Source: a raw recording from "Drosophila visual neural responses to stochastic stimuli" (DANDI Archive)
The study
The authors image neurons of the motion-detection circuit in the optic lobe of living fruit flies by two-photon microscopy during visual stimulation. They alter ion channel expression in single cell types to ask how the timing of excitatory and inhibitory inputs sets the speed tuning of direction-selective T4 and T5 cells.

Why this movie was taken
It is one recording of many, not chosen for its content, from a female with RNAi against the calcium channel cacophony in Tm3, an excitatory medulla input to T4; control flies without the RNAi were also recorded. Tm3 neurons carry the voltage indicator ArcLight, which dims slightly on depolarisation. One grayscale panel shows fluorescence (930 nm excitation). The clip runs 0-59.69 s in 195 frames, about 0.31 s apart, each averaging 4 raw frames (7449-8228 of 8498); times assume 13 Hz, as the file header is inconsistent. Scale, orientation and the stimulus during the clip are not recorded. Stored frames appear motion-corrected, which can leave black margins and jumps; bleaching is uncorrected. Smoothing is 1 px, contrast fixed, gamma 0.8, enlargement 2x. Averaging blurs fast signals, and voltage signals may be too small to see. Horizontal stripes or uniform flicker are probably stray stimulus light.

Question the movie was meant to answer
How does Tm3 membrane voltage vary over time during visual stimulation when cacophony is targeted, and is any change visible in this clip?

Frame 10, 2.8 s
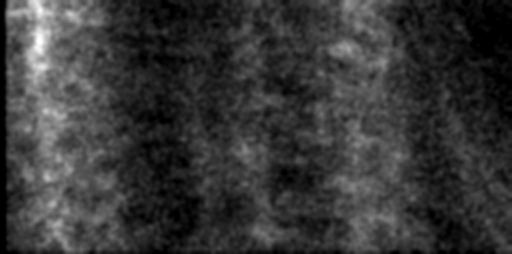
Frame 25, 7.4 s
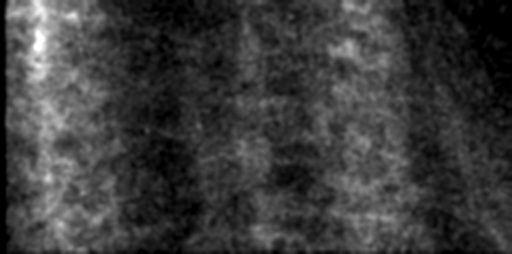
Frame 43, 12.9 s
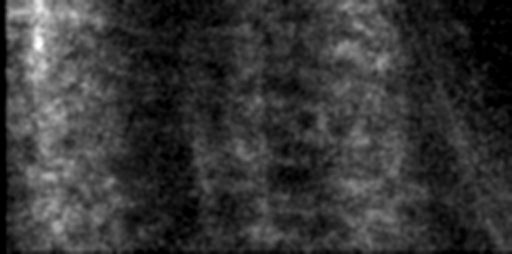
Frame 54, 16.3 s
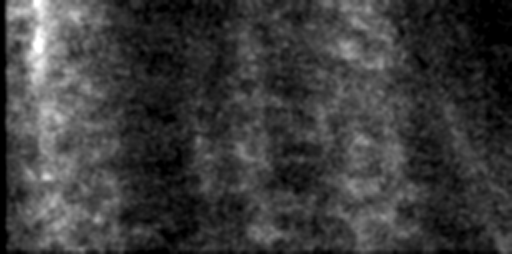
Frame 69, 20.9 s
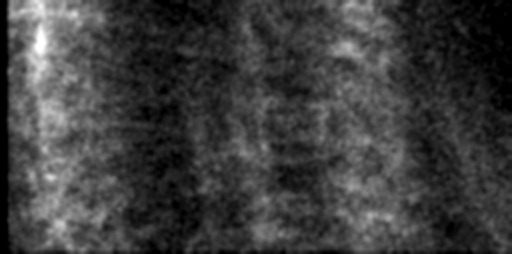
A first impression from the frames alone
Tm3 arbors dim together six times, about every 10 s and for almost 5 s each. Seen: all layers dim at about 2, 12, 22, 32, 43 and 53 s and return to the same bright level at about 7, 16, 27, 37.5, 48 and 57 s. The fall appears in the layers within one 0.3 s frame. Known: ArcLight dims on depolarisation, and Tm3 depolarises to brightness increments. Inference: Tm3 voltage follows a repeating stimulus and holds a maintained level for seconds despite cacophony RNAi. The polarity is open: the bright phase could be hyperpolarisation to darkness as easily as the dim phase is depolarisation to light. The stimulus is not recorded for the clip.

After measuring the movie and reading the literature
Fly visual neurons dim every ten seconds
In two of three flies of the same genotype, cells of the motion-detection circuit that carry a voltage sensor dim by several percent for about five seconds out of every ten, probably because they follow something repeating on the screen, although what was on the screen is not recorded.

What could not be tested comes first. The stimulus is not stored, there is no voltage-insensitive control, and no control fly is known to have seen the same stimulus. Cause, polarity and any role of cacophony are therefore inference, and a third fly of this genotype, in the same raw-frame window as the second, shows no clear cycle.

What is seen is robust. Tm3 cells carry ON signals through the medulla to T4. Here their layers dim six times, with down-steps 10.15 s apart on average and equal halves (square-wave r=0.79); the sine fit beats 1000 autocorrelated-noise simulations. All 64 blocks of the field take part. The first reader's timing was right, but the averaged fall takes about 1 s, the levels are not flat, the cycle starting at 22 s is weak against the low bright phase after it, and phase drifts by 0.3-0.4 s down the field. Late in each dip the inner layer is still below both neighbouring bright phases, in 6 of 6 dips here and 5 of 5 in the second fly.

The change is proportional to brightness, unlike stray light, and ranges from 3% to 9% across columns, unlike laser gain alone. Shifts are subpixel and sharpness is nearly equal, but a weak repeatable residual leaves room for a small focus contribution.

Could the processing have made it? Projection: none is described. Averaging four frames cannot create a 10 s cycle from slow signals; it could blur step speed and hide fast flicker. Flicker close to a multiple of the frame rate could alias to 10 s, but its phase should then turn through whole cycles down the scanned frame, whereas it moves only 10-15 degrees. Excerpting cannot create the rhythm, but it leaves unknown whether it runs throughout; motion-correction shifts are too small. The second fly's clip comes from an earlier part of its recording.

That fly, same RNAi, has the same period and a 6-13% offset-corrected fall. In total 2 of 3 flies of this genotype and 0 of 3 controls show the cycle clearly; differing brightness, planes and unknown stimuli mean this says nothing about cacophony.

I read it as the signature of a wide-field stimulus alternating every 5 s, in luminance or flicker contrast; the flicker test was inconclusive. This is probably ordinary design: 5 s ON/OFF flashes and contrast-switching noise are used in this circuit. The plateau is mildly interesting since Tm3 is classed as transient, but its input L1 has a sustained component. The source paper could not be opened. 'Despite cacophony RNAi' should be dropped until the full recording is aligned with the stimulus file in this fly and a matched control.

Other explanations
1. Stochastic/flicker epochs alternating with grey or low contrast (about 0.3; a variant of the explanation): the dataset title says stochastic stimuli, and switching full-field binary noise between low and high contrast was used by authors shared with the source. Against: fast shared variance does not clearly differ between halves (of 6 layer pairs in two flies, one p=0.047); 4-frame averaging could hide it.
2. Reverse polarity, the bright phase being the response to darkness, or the dim phase a response to OFF (about 0.25, overlapping the above): not excluded. The onset peak slightly favours the dim half as active.
3. Stimulus-locked brain or focus movement (about 0.1-0.15): sharpness differs by 1% (main) and 4% (second fly) and shifts are subpixel, but fine residual structure repeats weakly between odd and even cycles (r 0.19, 0.15; null 0.02), which a small focus shift or real cell-to-cell differences could give.
4. Laser or detector-gain cycling (about 0.05): contradicted as sole cause by the 3-9% variation across columns. Fast noise shared by layers (r 0.86) is more uniform and may be partly instrumental.
5. Aliased fast flicker (<0.05): see full_report; row phase argues against.
6. Stray stimulus light (<0.03): does not scale with brightness.
7. Slow metabolic or pH change (<0.05): about 1 s steps argue against it.

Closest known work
Nearest opened: PMC12672718 (passages) groups Tm3 with the transient ON cells, from earlier step-response data. Same cell; here a multi-second plateau is seen in a population ArcLight signal under an unknown stimulus. What is left as new is only that plateau in two cacophony-RNAi flies, with cause untested.
PMC13211874 (passages): full-field ON and OFF flashes of 5 s each, 10 s epoch, while recording C2/C3, T4/T5 or Mi1 calcium. Same 5+5 s timing; different cells, indicator and manipulation.
PMC8967382 (passages): L1, considered the main ON-pathway input, has a transient contrast component and a sustained luminance component; 10 s full-field flashes. Possible upstream source of the plateau; calcium, not Tm3.
PMC10256145 (passages): Tm3 calcium responses to 1 s luminance steps; describes the contrast-switching noise of Matulis et al. 2020.
Tried, not open: PMC7003801 (Matulis et al.) and PMC9474608 (source).

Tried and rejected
Stray additive light: rejected by proportional scaling. Uniform laser/gain change as sole cause: rejected by layer gradient. In-plane motion as main cause: rejected; focus: mostly, not fully. AR(1) noise: rejected. Row-dependent aliasing: no full-cycle phase change down the frame. Flicker-variance test: inconclusive. Genotype comparison: not possible. The script in a check stopped at the registration step; it was redone in a check.

